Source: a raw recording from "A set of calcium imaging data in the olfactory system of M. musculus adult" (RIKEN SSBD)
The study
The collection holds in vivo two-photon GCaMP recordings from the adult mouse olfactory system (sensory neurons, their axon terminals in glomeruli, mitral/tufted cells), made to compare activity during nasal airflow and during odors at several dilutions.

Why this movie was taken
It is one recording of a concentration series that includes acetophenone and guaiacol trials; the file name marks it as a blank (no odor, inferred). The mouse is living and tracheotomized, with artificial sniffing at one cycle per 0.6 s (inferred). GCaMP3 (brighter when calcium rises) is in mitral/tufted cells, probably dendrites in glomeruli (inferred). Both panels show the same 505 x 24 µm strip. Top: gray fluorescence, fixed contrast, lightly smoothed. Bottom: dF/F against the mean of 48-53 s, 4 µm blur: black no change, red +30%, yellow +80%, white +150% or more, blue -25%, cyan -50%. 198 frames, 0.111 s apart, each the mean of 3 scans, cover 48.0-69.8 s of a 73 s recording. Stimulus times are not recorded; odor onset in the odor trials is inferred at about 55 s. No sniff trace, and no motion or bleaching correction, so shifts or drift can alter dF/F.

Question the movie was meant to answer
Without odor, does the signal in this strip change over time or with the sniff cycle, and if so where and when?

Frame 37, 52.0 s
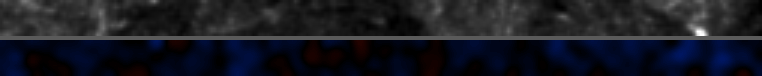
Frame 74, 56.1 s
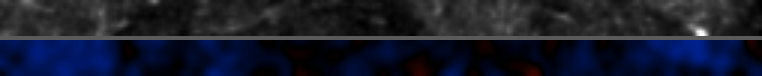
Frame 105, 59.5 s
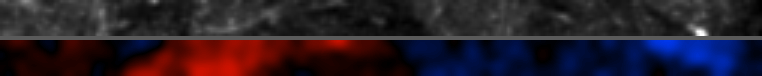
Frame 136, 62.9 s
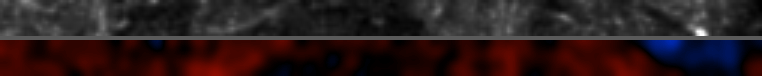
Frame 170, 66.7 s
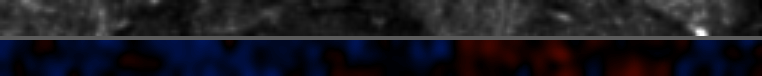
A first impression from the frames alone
A supposed no-odor trial contains an odor-like excitation and suppression map lasting about ten sniffs. Seen: the patch steps up from about 56.4 s, gives about ten sniff-locked pulses and drops within about one sniff after 62.4 s, while neuropil on the other side of the border stays below its mean for the same period. The sharp on and off suggest an imposed stimulus more than a wandering brain state. Known: odors excite some glomeruli and inhibit others. Earlier notes report that the map resembles the guaiacol 1:100 trial and not acetophenone. Inferred: trace odor left in the line, a mislabelled trial or a valve-linked flow change. If it is carry-over, the blank would be a very sensitive assay of trace guaiacol, and baselines from this series would need correction.

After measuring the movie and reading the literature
A "no-odor" trial shows an odor-like response
In the one recording labelled as having no odor, part of a mouse's smell-processing brain brightened and a neighbouring part dimmed for about six seconds, in a pattern resembling the one guaiacol (smoky odor) trial available; the cause is untested, with a trace of odor or another delivery fault most likely.

What cannot be tested comes first. There is one blank, one guaiacol trial and one mouse, with no stimulus or flow log, so the cause is inferred. One available test, sniff phase, went against guaiacol.

What is seen is firm. In this one blank, a patch of mitral/tufted neuropil rises 43%, its neighbour 16%, and tissue beyond the border falls 8-23% from about 56.6 to 62.7 s. The event is about fifteen pre-period SDs, and 0 of 52 overlapping non-stimulus windows in the blank and acetophenone trials reaches half its size. Six baselines, both halves of the strip and the separate dF/F panel give the same signs. Three-scan averaging cannot create a six-second step, and no lateral image shift accompanies it. The excerpt does hide the first 48 s, so earlier similar events are unknown.

The reader's pulses are the continuing sniff rhythm on a higher level: relative modulation is 0.134, 0.148 and 0.128 before, during and after.

The map resembles guaiacol in 1 of 1 trial (r=0.857) and acetophenone in 0 of 3. Acetophenone carry-over is very unlikely, since even 1:8100 strongly excites two regions that the blank suppresses.

Guaiacol itself is weaker than the correlation suggests. The left tissue, its first and largest target, is flat, and cols 185-210 change in the opposite direction. Guaiacol shifts the patch phase by -0.71 rad, the blank by +0.06. Early and late guaiacol maps do not match over the whole strip. Onset in the same patch is 0.4-0.9 s late and the end about 1.1-1.3 s late, a smaller delay than comparison with the strongest acetophenone regions suggests. A ramp near the bright structure and a brief patch rise at 54 s begin before the main step.

I hold a weak unintended stimulus at about 50%, guaiacol specifically at 28%. A network state (20%), a flow change (18%) and a labelling fault (7%) remain. File numbers may be an alphabetical sort, so they cannot establish what preceded the blank.

Trace responses are ordinary given known picomolar-nanomolar sensitivity, and mitral/tufted responses can change form with concentration. The nearest opened comparison, an imposed-airflow study, reports blanks with no response. What remains is a single unexplained blank. The probable source paper was not readable. The useful lesson is limited: this trial should not serve as a noise reference until its stimulus record is checked. Repeated blanks with valve, flow and photoionisation records would decide.

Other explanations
1. Spontaneous or network state, about 20%. For: precursor at 54 s, unchanged sniff phase, gradual ramp at 215-245, partial resemblance late in acetophenone 1:2700 (r up to 0.63, projection up to 0.08 in 0.6-s bins). Against: 0 of 52 non-stimulus windows reach even half the plateau. Those windows overlap and cover only about 13 s in each of 4 trials, so this is a weak bound.
2. Valve-linked flow or pressure change, about 18%. For: imposed-looking window; sniff phase unchanged. Against: left-tissue relative modulation constant (0.149, 0.149, 0.149), patch nearly so. No flow record, and sensitivity of this measure to a flow change was not calibrated.
3. Mislabelled trial or wrong vial, about 7%. Trial 18-like guaiacol 1:100 is contradicted by left tissue and after-activity; weaker dilutions are open.
4. Motion, focus or processing artefact, about 3%. Remainder unassigned.
File numbers may simply be a natural sort of the labels (Acp100...Acp8100, Blank, Gua100), so acquisition order is unknown (inference). If they are times, the blank preceded this guaiacol trial, which weakens simple carry-over.

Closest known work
Nearest opened: PMC3027679: rat bulb, imposed deodorised airflow gives respiratory patterning, and blank trials never evoked a response. Same: a blank control under imposed nasal airflow. Differs: here 1 of 1 blank has a sustained map. What is left as new is only this single unexplained instance.
PMC9352350 (opened): picomolar-nanomolar odor sensitivity of mouse glomerular inputs; parts washed to limit inter-trial contamination. Makes trace odor plausible; sensory input, not M/T; guaiacol not found in it.
PMC11908152 (opened; preprint): M/T glomeruli change non-monotonically with concentration, some switching from suppression to excitation. Relevant to why a weak-odor map need not be a scaled strong one; no blank event seen in the passages read.
PMC7378796 (opened): baseline sniff-locking without odor; no multi-second blank response in passages read.
PMC7335155 (opened): blanks used as the noise distribution.
PMC4585128 (opened): nothing relevant in the passage returned.

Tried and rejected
Acetophenone carry-over: r=-0.24 with 1:8100. Early guaiacol map: r=0.67, p=0.20; 0.93 only after a post hoc cut. Guaiacol after-activity: r=0.51, p=0.13. Sniff-phase match to guaiacol: failed. Ordering trials by baseline image: blank nearest to acetophenone 1:8100 (0.945), not decisive. Extra guaiacol dilution: refused. Alternative baselines, row halves and clipping did not remove the event. Smooth maps have few effective degrees of freedom, and the guaiacol comparison rests on one trial.

